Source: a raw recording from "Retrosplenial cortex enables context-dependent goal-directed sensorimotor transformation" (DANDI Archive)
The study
Thirsty head-fixed mice learn to lick for water within 1 s of a 3 ms deflection of one whisker, but only in one of two alternating background noises; licking after a 10 ms tone is always rewarded. The authors ask how context changes cortical activity flow from sensation to movement.

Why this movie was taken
It is one of many task sessions, not chosen for what it shows. Awake mouse PB187; left dorsal cortex through cleared skull, widefield, single cells unresolved. jRGECO1a (line inferred): brighter means more population calcium, but blood volume also alters brightness. One dF/F panel, black -3.1% to white +7.4%, each pixel's 25th percentile subtracted; no haemodynamic, motion or bleaching correction. Anterior right, lateral up, midline at bottom; top right corner is outside the brain. 0-29.85 s, 200 frames, each averaging 15 raw frames (0.15 s); smoothed, enlarged 2x; pixels given as 27.8 µm. Pink noise (whisker rewarded): 2.9 s whisker, lick ~3.4 s, water; 10.4 s no stimulus, no lick; 21.3 s tone, lick ~21.7 s, water. Other movements unlisted. Approximate atlas positions (x,y %): whisker S1 (36,42), S2 (34,26), auditory (26,18), tongue/jaw S1 (61,41), M1 (74,52), anterolateral motor (80,66), whisker M1/M2 (70,81), retrosplenial (43,90).

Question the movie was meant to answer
Where and when does brightness change across dorsal cortex, if at all, around each trial and between trials?

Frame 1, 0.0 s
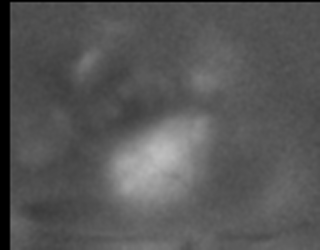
The dorsal cortex is a sheet of connected areas: whisker S1 and S2 receive touch, auditory cortex receives sound, and frontal and motor areas help turn either into a lick. When many neurons fire together, calcium enters them and jRGECO1a brightens, so each region reports a pooled signal from cell bodies and neuropil, with some blood-volume contribution. In other work, a whisker deflection excites whisker S1 and S2 within tens of milliseconds, then whisker motor cortex and, if the mouse licks, anterolateral motor and tongue/jaw areas. At 0.15 s per frame, much of that sequence will merge. The experiment asks how background noise gates this flow; here pink noise makes the whisker rewarded.

About 3 s before the whisker stimulus, the cortex is already active, but locally. A broad territory medial to whisker S1 and lateral to retrosplenial cortex is roughly 4% above its baseline. By position it is probably limb and trunk sensorimotor cortex, so a postural or limb movement is a plausible cause, though none is documented. Weaker foci lie near the auditory/S2 border and lateral to tongue/jaw S1. Whisker S1 and most frontal motor cortex stay near baseline, so the whisker-to-lick pathway looks largely quiet. One frame cannot show whether the active patch is rising or fading.

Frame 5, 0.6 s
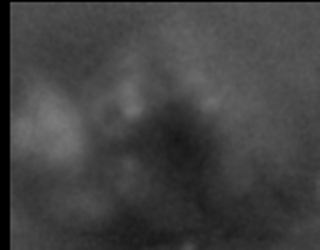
Limb and trunk sensorimotor cortex is shutting down, which settles the open question: the patch was fading. Its signal falls from roughly 4% above baseline to nearly 2% below at the anterior centre within 0.6 s, most steeply between 0.15 and 0.45 s. The anterior part goes first, while a small posterior remnant lingers. Population firing has probably dropped and calcium is being cleared; so rapid a fall suggests mainly neuronal change, although increased blood volume could deepen the trough.

As this area quiets, a posterior territory, probably visual cortex, takes over. Its medial border first dips to about -2% at 0.3 s, and from 0.45 s the territory rises to nearly 2%. It looks like a separate area pausing and then switching on, since the first patch does not travel there. Small, weak foci also appear near whisker S1 and tongue/jaw S1, whereas the auditory/S2 focus fades. The whisker stimulus is still over 2 s away, so these are ongoing fluctuations, perhaps tied to unlisted whisking, orofacial or postural movement, rather than task-evoked responses.

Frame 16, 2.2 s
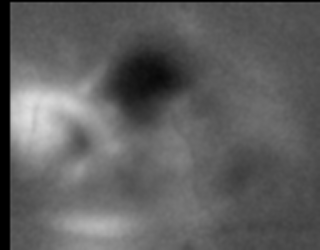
Dorsal cortex swings between regional silence and activation before any task stimulus. Visual cortex first strengthens, to about 3% at 0.8 s and again at 1.4 s. From 0.9 s, signal falls around tongue/jaw S1, reaching the -3.1% display floor by about 1.1 s and spreading through adjacent sensorimotor cortex. Whisker S1 briefly rises to about 2% at 1.4 s, but by 2.0 s the trough covers it too, with separate troughs in probable visual cortex and medial motor cortex, all at the floor. Then nearly the whole field rises by about 2.5% within a single 0.15 s frame. By 2.2 s most areas have recovered, leaving low signal mainly between whisker S1, S2 and tongue/jaw S1. Visual cortex rebounds to roughly 6% around a small low core, and a posterior medial strip, probably retrosplenial or medial visual cortex, returns to about 4% after an earlier rise at 1.7 s.

This resembles the large, slow fluctuations of quiet wakefulness, which can differ between areas (PMC6331430), when local neurons fall silent and then fire together, though this mouse's state is unlisted. Blood volume changes too slowly to explain the rebound alone. The brain's edge shows none of the sharpening that movement would produce, so motion is not evident, although a field-wide optical change cannot be excluded. The whisker stimulus will therefore reach a cortex already fluctuating by several percent.

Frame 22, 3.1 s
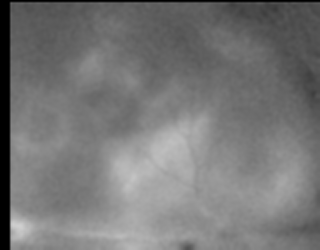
The whisker pathway lights up around the stimulus, but on top of an ongoing rebound. From 2.4 to 2.5 s, signal is low just anterior to whisker S1/S2. It has largely recovered by 2.7 s, when cortex bordering whisker S1 medially and a small spot near tongue/jaw S1 are already at about 5%, before the stimulus. At 2.9 s, cortex around the whisker S1/S2 border rises to about 5%, reaching about 7% at 3.0 s, while a separate focus of about 3% appears near whisker motor cortex. This pairing fits touch input relayed from sensory to motor cortex, as trial averages show in related mice (PMC8285666), though 0.15 s frames cannot show the order. In another session from this mouse, the same kind of deflection raised whisker S1 only from 3.0 s, with a peak at 3.2-3.3 s, so part of the early rise here probably belongs to the rebound.

By 3.1 s, before the listed lick, S1/S2 falls to about 2%, while limb/trunk sensorimotor cortex reaches about 4-5% and medial frontal cortex about 3%. Activity has probably shifted toward movement-related areas, perhaps with body or orofacial preparation. So steep a fall is fast for jRGECO1a, whose half-decay after visual responses is about 0.4 s (PMC4846379), and contrast sharpens at the brain's edge, so motion may contribute.

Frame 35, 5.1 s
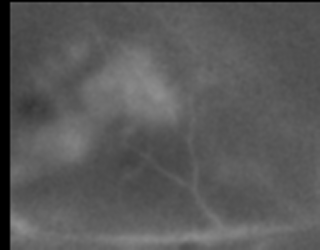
The cortex shifts from touch processing to licking and drinking. At 3.5 s, just after the listed lick, tongue/jaw S1 reaches about 7% and a weaker arc runs through M1 and anterolateral motor cortex. This fits motor drive plus feedback from the moving tongue and water, which one trial cannot separate. Whisker S1 meanwhile falls about 2% below baseline, perhaps through inhibition or a pause after the touch response.

At 3.8 s, activity forms a band from tongue/jaw S1 through probable forelimb to trunk cortex, suggesting that the body moves with the lick. Frontal cortex fades first; the tongue/jaw and trunk foci shrink until 4.8 s, perhaps as licking wanes. Auditory cortex is active twice: it reaches about 3% at 3.3 s, around the lick itself, returns almost to baseline from 3.6 to 4.1 s, and rises again to about 2.5% from 4.4 to 4.7 s. Reward or licking sounds could drive either rise, but the first begins too early to be credited to water.

By 5.1 s whisker S1/S2 is back at about 3%, beside active visual cortex. That is too late for a direct touch response, so whisking or rebound is likelier. Midline and branching vessels turn brighter than tissue from 3.8 s and fade only slowly, so blood or motion contributes there.

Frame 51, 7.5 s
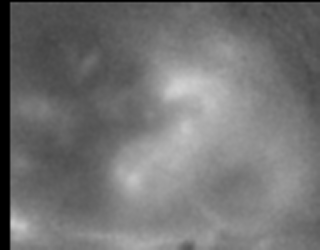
Dorsal cortex returns to regional pauses and rebounds, then enters a broad movement-like state without a listed stimulus or lick. Visual cortex falls from 5.3 s and reaches the display floor by 5.6 s, while whisker S1 and auditory cortex remain active; posterior medial cortex is lowest at 5.8 s. From 6.0 s the pattern reverses: visual cortex is already at about 3%, and sensorimotor cortex medial and anterior to whisker S1 drops to about -2% by 6.2-6.3 s, with whisker S1 itself just below baseline. This could be local networks pausing in turn or a spreading wave; the sampling cannot tell.

Sensorimotor cortex rebounds by 6.8 s and, after weakening at 7.0 s, reaches about 5% by 7.5 s in a band from tongue/jaw S1 to probable trunk cortex, with M1 and anterolateral motor cortex near 3%. Whisker S1 stays near baseline. The band resembles the one at 3.8 s, so body or orofacial movement is a plausible cause; this pattern is therefore not specific to whisker-triggered licking. Renewed contrast at the brain's edge leaves a motion contribution possible.

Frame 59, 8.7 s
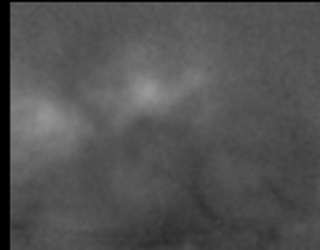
Activity narrows from the broad movement-like state to limb and trunk sensorimotor cortex, which surges and then falls silent. Tongue/jaw S1 and the frontal arc fade from 7.7 s, while probable limb cortex rises from about 4% to the display ceiling (7.4%) by 7.8 s and holds it to 8.0 s, with an arm toward probable forelimb cortex. Probable trunk cortex, behind it, peaks slightly later and lower, at about 5.5%. Because the two ends of the band separate, it is not one fixed unit. A postural or limb movement, with motor drive and body feedback, is plausible, but an internally generated burst would look similar.

The signal drops to about 4% by 8.2 s and near baseline by 8.7 s, a fast decline suggesting that firing stopped. The territory resembles the patch at 0.0 s, so this network recurs without a listed stimulus. As it quiets, the anterior border of whisker S1 and probable visual cortex reach about 3%. Medial cortex and vessels darken by 8.6 s, perhaps because delayed vessel dilation absorbs more light, though motion could contribute.

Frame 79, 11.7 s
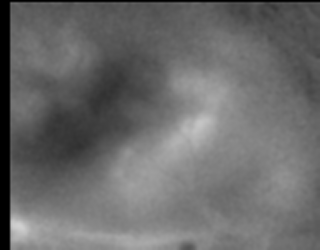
Dorsal cortex passes through the no-stimulus trial still alternating between posterior sensory activity and a limb/body network. Around 9.2 s, cortex bordering whisker S1 and a small patch beside visual cortex fall to about -2%, reaching the display floor with cortex near tongue/jaw S1 at 9.5 s. By 9.8 s, probable forelimb-to-trunk cortex reaches about 5% with a weaker medial frontal focus, while visual cortex falls below baseline. Most areas are near or below baseline at 10.2 s, just before the 10.4 s trial.

During the trial, sensory areas switch on without whisker deflection or tone. Whisker S1 reaches about 2-3% from the frame spanning 10.4 s, with a similar rise in tongue/jaw S1, and visual cortex reaches about 3-4% by 10.7 s. The strongest event is a discrete surge to about 5% at 10.8 s near the posterior border of auditory cortex, which fades over about 0.5 s. An unlisted sound, self-generated movement or an internal burst could cause these rises, so activity here need not be stimulus-driven; whisker S1 stays below its ~7% peak around the stimulus.

From 11.4 s cortex between visual cortex and whisker S1 falls, to about -3% at 11.6 s, while tongue/jaw S1 holds about 3%. By 11.7 s the tongue/jaw-to-trunk band and frontal cortex return, weakening any lick-specific reading of that pattern. Body movement is plausible; brighter midline vessels and sharper edge contrast suggest blood or motion contributes.

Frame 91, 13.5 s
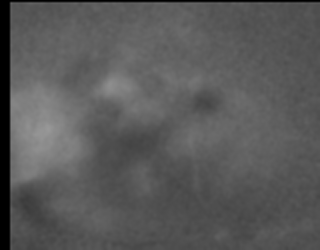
Dorsal cortex completes the broad movement-like state and then hands activity back to posterior sensory areas. At 12.0 s the lateral border of tongue/jaw S1 reaches about 7%, with a 3-4% arc through M1 and anterolateral motor cortex, just after a brief rise of auditory cortex to about 4% at 11.9 s. This nearly matches the pattern after the rewarded lick, including its early auditory focus, yet no lick or reward is listed. An orofacial movement is likely, perhaps a lick outside the scored window. By 12.3 s the focus and arc have mostly faded and the brain's-edge contrast is gone, as if movement had stopped.

Limb/trunk cortex outlasts them, holding about 4% from 12.5 to 12.8 s, then subsides by 13.2 s. Whisker S1 emerges from its trough as small, shifting patches of about 2-3%, and visual cortex reaches about 3% from 13.2 s. Similar orders followed the lick and the 7.5 s episode, so this may be a recurring way of leaving a movement state. Vessels along the midline darken slightly by 12.6 s, so blood volume may contribute there.

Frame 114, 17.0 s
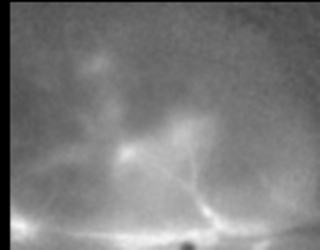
Dorsal cortex splits into an active visual territory and a deep sensorimotor pause, then breaks into a rapid series of bursts and pauses before limb/trunk cortex fires, with no listed stimulus or lick. Visual cortex strengthens to about 4% by 14.0 s and holds to 15.6 s. Meanwhile a trough beside tongue/jaw S1 reaches the display floor, eases, and by 14.7 s engulfs sensorimotor and much of frontal cortex, probably because local firing has collapsed.

Within one frame, at 14.9 s, tongue/jaw S1 rebounds to about 4%. Anterior whisker S1 follows with about 4% at 15.0 s, then becomes a discrete trough at 15.3 s while tongue/jaw S1 again reaches about 4% with a frontal arc. Whisker S1 is low here without preceding touch but just after its own burst, so a pause after any strong activity fits as well as post-touch inhibition. It is not silenced as a unit: by 15.5 s its posterior part is at about 4% beside the low anterior edge. Probable retrosplenial cortex flashes to about 6% at 15.6 s, and limb/trunk cortex follows at about 4% at 15.8 s as visual cortex fades.

After near-baseline calm at 16.4 s, a crescent at whisker S1 grows to about 4% at 16.7 s and vanishes before limb/trunk activity returns at 17.0 s, with foci near 6%. Body movement is plausible. Vessels brighten there within one 0.15 s frame, faster than dilation alone should allow, so motion probably contributes.

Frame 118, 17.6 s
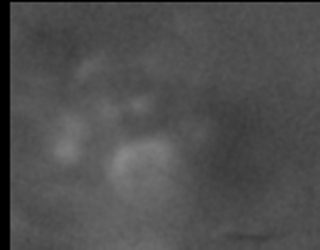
Limb and trunk sensorimotor cortex drops out of the movement-like state in stages. The anterior arm, next to tongue/jaw S1 and probably forelimb cortex, falls from about 5% to near baseline by 17.4 s. Probable hindlimb/trunk cortex holds near 6% until 17.1 s, then declines steadily to about 2%, so firing there probably ended later or tapered off. M1 and neighbouring frontal cortex dip slightly below baseline.

From 17.4 s, a focus in probable visual cortex emerges and reaches about 2%, and a smaller spot appears at the anterior border of whisker S1 by 17.6 s. A weak auditory/S2 focus peaks around 17.1 s and fades. This again fits the exit sequence, with trunk outlasting the frontal areas and posterior areas following, although nothing listed marks a movement.

The bright vessels and general haze vanish within 0.15 s while the trunk focus stays, so motion probably inflated the 17.0 s frame but does not explain that focus.

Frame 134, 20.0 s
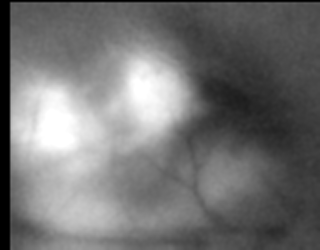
Whisker sensory and motor areas and visual cortex surge together after a deep posterior pause, more than a second before the tone. Trunk cortex is back near baseline by 18.0 s, while visual cortex sinks from 17.9 s, touches the display floor at 18.2 s and stays there in part until 18.9 s. A separate trough forms in probable retrosplenial cortex at 18.8 s, and tongue/jaw S1 reaches the floor at 18.9 s as auditory cortex briefly rises to about 3%, so local firing has probably paused in several areas but not everywhere.

At 19.2 s the whisker S1/S2 border reaches about 4% and whisker motor cortex about 2%. Both persist, and at 20.0 s the sensory focus jumps within one frame from about 4% to the ceiling, mainly at its anterior side. Self-generated whisking would engage this pair, although an internal burst through their reciprocal connections is also possible. Whisker S1 thus matches its peak around the stimulus without any listed touch.

Visual cortex swings from floor to ceiling within about 1 s, mostly after 19.5 s, and posterior medial cortex follows to about 5%, perhaps as rebound or arousal. Vessels stay darker than the bright territories they cross and the brain's edge does not sharpen, so the surge arises in tissue rather than from motion. Lateral M1 falls below baseline, unlike the earlier lick-like states.

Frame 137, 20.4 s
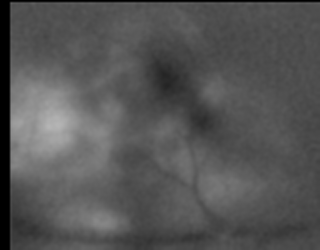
Whisker sensory cortex ends its surge in an interrupted way: it drops, partly rebounds, then falls silent. The focus at the anterior side of whisker S1/S2 falls from the ceiling to about 1-2% by 20.1 s, returns as a V-shaped patch near 4% at 20.3 s, and becomes an oblique trough of about -1.5% reaching toward tongue/jaw S1 by 20.4 s. Whisker motor cortex dips and recovers with it but then stays near 1-2%, so the pair is coupled only loosely. Repeated whisking bouts or internal bursts followed by a local pause could explain this. The first drop is faster than jRGECO1a normally clears calcium, so part of it may be non-neuronal.

Visual cortex stays near 4% after its own drop, and posterior medial cortex shrinks to a patch of about 2-3%, so the posterior network outlasts the whisker surge. Lateral M1 returns to baseline. All this precedes the tone.

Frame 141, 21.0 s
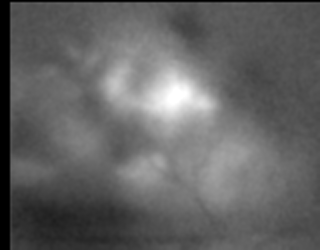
Sensorimotor cortex between whisker S1/S2 and tongue/jaw S1 falls silent together, then fires in an abrupt burst about 0.3 s before the tone. From 20.4 s the trough deepens, and by 20.9 s its core reaches the display floor and it has spread through tongue/jaw S1 into lateral frontal cortex, suppressing a small active spot there. Within one frame the signal reaches the ceiling beside that core, with a second focus of about 5% near the whisker S1/S2 border. Limb/trunk and medial frontal cortex, near whisker motor cortex, rise to about 3%, while lateral frontal cortex merely recovers.

So fast a reversal favours synchronous firing after a pause over blood volume; self-generated whisking or orofacial movement could also trigger it. It cannot be a tone response.

Visual cortex peaks near 5% at 20.6 s and fades to about 2%. Probable retrosplenial cortex drops, partly recovers at 20.9 s and drops again, so the two posterior areas are not one unit.

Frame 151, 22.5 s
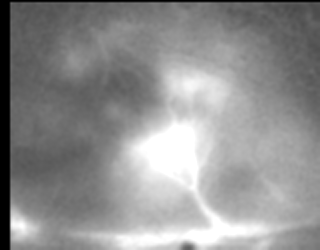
Dorsal cortex passes from repeated sensory bursts into a lick-and-body state around the tone. The burst seen at 21.0 s breaks off within one frame: at 21.2 s its centre falls to about 1%, and lateral M1 and frontal cortex sink to the display floor. A second burst then returns to the ceiling over anterior whisker S1/S2 and toward tongue/jaw S1 at 21.3 s, in the frame that includes the tone. The recurrence and non-auditory position favour a continuing spontaneous series, but one trial cannot exclude a contribution from sound.

By 21.5 s the focus has dropped to about 5%, while anterolateral motor cortex reaches about 4% and limb/trunk cortex about 4-5%, just before the listed lick. This fits lick and body preparation, though the brain's edge sharpens at the same moment. By 21.8 s lateral tongue/jaw S1 and a frontal arc are active, as after the first lick, and whisker S1 is slightly below baseline without touch, but again after its own burst, so a pause is as likely as suppression by licking. Auditory cortex shows only a weak focus of about 2.5-3% from 21.8 s, so tone and reward sounds cannot be separated.

Limb/trunk cortex dips at 21.9 s, then climbs from about 4% at 22.1 s to a saturated patch at 22.5 s, probably with body movement. Midline and branching vessels brighten alongside and border the patch, so blood or motion may inflate it.

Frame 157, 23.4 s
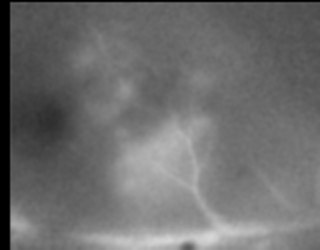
Limb and trunk sensorimotor cortex winds down from its post-lick burst, with forelimb-side activity ending before the hindlimb/trunk core. The saturated patch loses its anterior, lateral part first and shrinks posteriorly by 22.8 s, when probable trunk cortex is at its peak of about 6%. It then falls to about 5% by 23.1 s, pauses there, and reaches about 4% by 23.4 s, suggesting that firing tapers off as a postural movement ends. Tongue/jaw S1 drops from about 7% to 3% by 22.9 s and to about 2% by the end, probably as licking subsides. Auditory cortex stays near 3% from 22.5 to 23.0 s, too late for a direct response to the 10 ms tone; sounds of licking are possible.

Visual cortex sinks to about -1.5% from 22.9 to 23.3 s, then begins to recover, so my earlier exit sequence, with visual cortex rising as trunk fades, is not fixed. Whisker S1 regains only a small patch of about 2%. Vessels remain bright but lose about a third of their contrast as the trunk patch fades, so blood or motion may share part of that decline; the shift of the peak from forelimb to trunk cortex is harder to explain that way.

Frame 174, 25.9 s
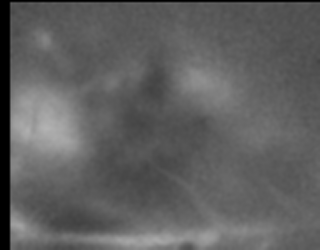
Limb and trunk cortex fires once more, then finally falls silent, and posterior cortex takes over in steps. The patch regains about 5-6% on its forelimb side at 23.6-23.7 s, falls to about 3-4% at 23.9 s and is gone by 24.3 s, leaving a relatively dark area near baseline at its anterior side that then reaches toward whisker S1. Probable retrosplenial/medial visual cortex rises to about 4% at 24.3 s and fades as visual cortex strengthens. Visual cortex weakens to about 1% at 24.9 s, peaks near 4.5% at 25.5 s, falls to about 2% at 25.8 s and returns to about 4% at 25.9 s, while medial cortex dips toward baseline at both peaks. This opposition again shows two posterior networks. A dark vessel crosses the visual patch, so the brightness comes from tissue. The exit sequence thus does occur after this lick, only later, so I dismissed it too early.

Tongue/jaw S1 reactivates at 24.0 s (about 4%) and again at 25.5 s without a clear frontal arc, perhaps through mouth sensation or small orofacial movements, though an internal burst is possible. Whisker S1 ends near baseline after brief patches at its borders.

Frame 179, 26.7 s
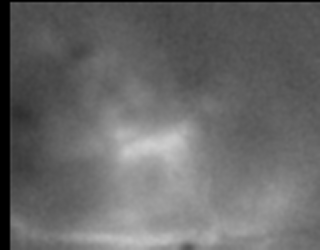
Posterior and sensorimotor networks trade places again: visual cortex shuts down and limb/trunk cortex fires, with no listed stimulus. Visual cortex peaks near 5% at 26.1 s, loses over half of that by 26.3 s, and its posterior edge sinks to about -2% by 26.6 s. Tongue/jaw S1 fades over the same frames. Cortex between it and whisker S1/S2 pauses at about -1.5% at 26.3 s, then recovers, so suppression is not confined to the visual network.

A small focus at the medial border of whisker S1 appears during this pause and stays put to 26.6 s, joined by a weaker patch beside it. Within one frame, neighbouring probable limb cortex jumps to over 5%, while medial cortex and medial frontal cortex reach about 2-3%. The focus may be an early-recruited site, with synchronous firing following, perhaps as a limb or postural movement begins. Branching vessels become less distinct as the burst appears, arguing against blood or motion as its main source.

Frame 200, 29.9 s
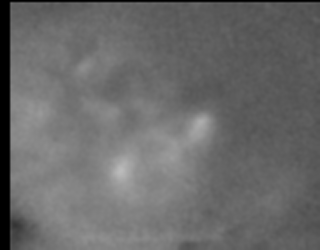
Limb and trunk sensorimotor cortex shuts down, pauses, and then fires its strongest burst since the tone-trial lick, with no listed stimulus or lick. The earlier burst holds about 5% until 27.0 s and is near baseline by 27.3 s, while visual cortex rebounds to about 4% and tongue/jaw S1 keeps a weak focus. Most areas are near baseline at 27.8 s, with visual cortex still slightly raised.

A faint arc in probable forelimb cortex and a patch of about 3% near auditory cortex precede the burst, which builds over about 0.7 s and saturates on the forelimb side at 28.8 s with weak medial frontal activity. Visual and posterior medial cortex rise with it to about 4%, so here posterior areas join the limb network instead of following it. After a brief dip the burst peaks a second time at 29.3 s, now in probable hindlimb/trunk cortex. Such a shift might accompany a limb or postural movement, though an internal burst could look similar. By 29.9 s two foci of about 4% remain, in hindlimb/trunk cortex and beside tongue/jaw S1, so the forelimb-first decline is not complete. The midline band is weaker than at 26.7 s and the brain's edge sharpens little, making motion an unlikely main source.

The session's large signals are therefore not confined to trials.

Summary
Dorsal cortex acts as linked territories that take turns being active; jRGECO1a reports each one's pooled calcium, with some blood and motion signal. Limb/trunk cortex was active at 0.0 s and quiet by 0.6 s, and regional pauses and rebounds followed. Around the 2.9 s whisker stimulus, whisker S1/S2 reached about 7% (3.0 s) with a whisker motor focus. After the lick, tongue/jaw S1 and a frontal arc rose (3.5 s), then a band to trunk cortex (3.8 s). Similar broad states returned with no listed event at 7.5 and 12.0 s, and partly at 15.3-15.8 s. The no-stimulus trial brought modest whisker S1 and visual activity (10.4-11.3 s) and a 5% surge near auditory cortex (10.8 s). Whisker S1/S2 surged at 20.0 s; bursts at its anterior side followed at 21.0 s, before the tone, and 21.3 s, with a near-silent frame between. Around the tone-trial lick, anterolateral motor and limb/trunk cortex rose (21.5 s), then tongue/jaw S1 (21.8 s), and limb/trunk cortex peaked last (22.5 s). Limb/trunk cortex fired again at 26.7, 28.8 and 29.3 s, perhaps with unlisted movements, leaving two foci at 29.9 s.

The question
Partly. Where and when brightness changed is clear: whisker S1/S2 at 2.9-3.0 s, tongue/jaw and frontal cortex at 3.5 s and 21.5-21.8 s, and limb/trunk cortex at 3.1-4.3 and 22.1-23.7 s. What caused the changes is not. The whisker response sits on a rebound already under way at 2.7 s. The burst at 21.3 s coincides with the tone but repeats one 0.3 s earlier, outside auditory cortex, where only 2-3% appears later. Equally large signals occur between trials (8.0, 20.0, 28.8 s). Sharpened contrast at the brain's edge marks probable motion around the licks, at 7.5 and 12.0 s and weakly at 17.0 s, but not during the fast pauses and rebounds; bright vessels (3.8, 17.0, 22.5 s) add blood or motion. A calcium-insensitive recording from another mouse showed vessel, midline and edge changes, with smaller frame-to-frame steps. Each trial type appears once, 0.15 s frames blur the sensory-to-motor order, and with only pink noise, context gating is untested.

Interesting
1. Tongue/jaw S1 and the frontal arc activate without a listed lick (7.5, 12.0, 15.3 s). They may accompany unscored licks or other orofacial movements. The pattern is fairly certain, its cause is not. Face and body video, with isosbestic or reflectance correction, would test it.

2. Whisker S1 dips while tongue/jaw S1 is active at 3.6, 11.9 and 21.9 s, and at its anterior edge at 15.3 s, but not at 7.5 or 24.0 s. Every dip follows whisker S1 activity, evoked or spontaneous, so a pause after its own activity is as likely as suppression by licking. Confidence is moderate for the pattern, low for the mechanism. Whisker deflections timed during and outside licking, with recordings from whisker S1 inhibitory neurons, would separate these.

3. Deep regional pauses often precede strong bursts (2.1 to 2.2 s, 14.7 to 14.9 s, 20.9 to 21.0 s, and more slowly 18.6 to 19.8 s in visual cortex). These could be the large, slow fluctuations of quiet wakefulness (PMC6331430), which may alter how a stimulus is processed. Confidence is moderate: the brain's edge shows no movement then, but some falls (20.0 to 20.1 s, 21.0 to 21.2 s) outpace the roughly 0.4 s half-decay of jRGECO1a (PMC4846379). Full-rate frames, simultaneous electrodes and pupil size, with stimuli sorted by pre-stimulus state across many trials, would test this.

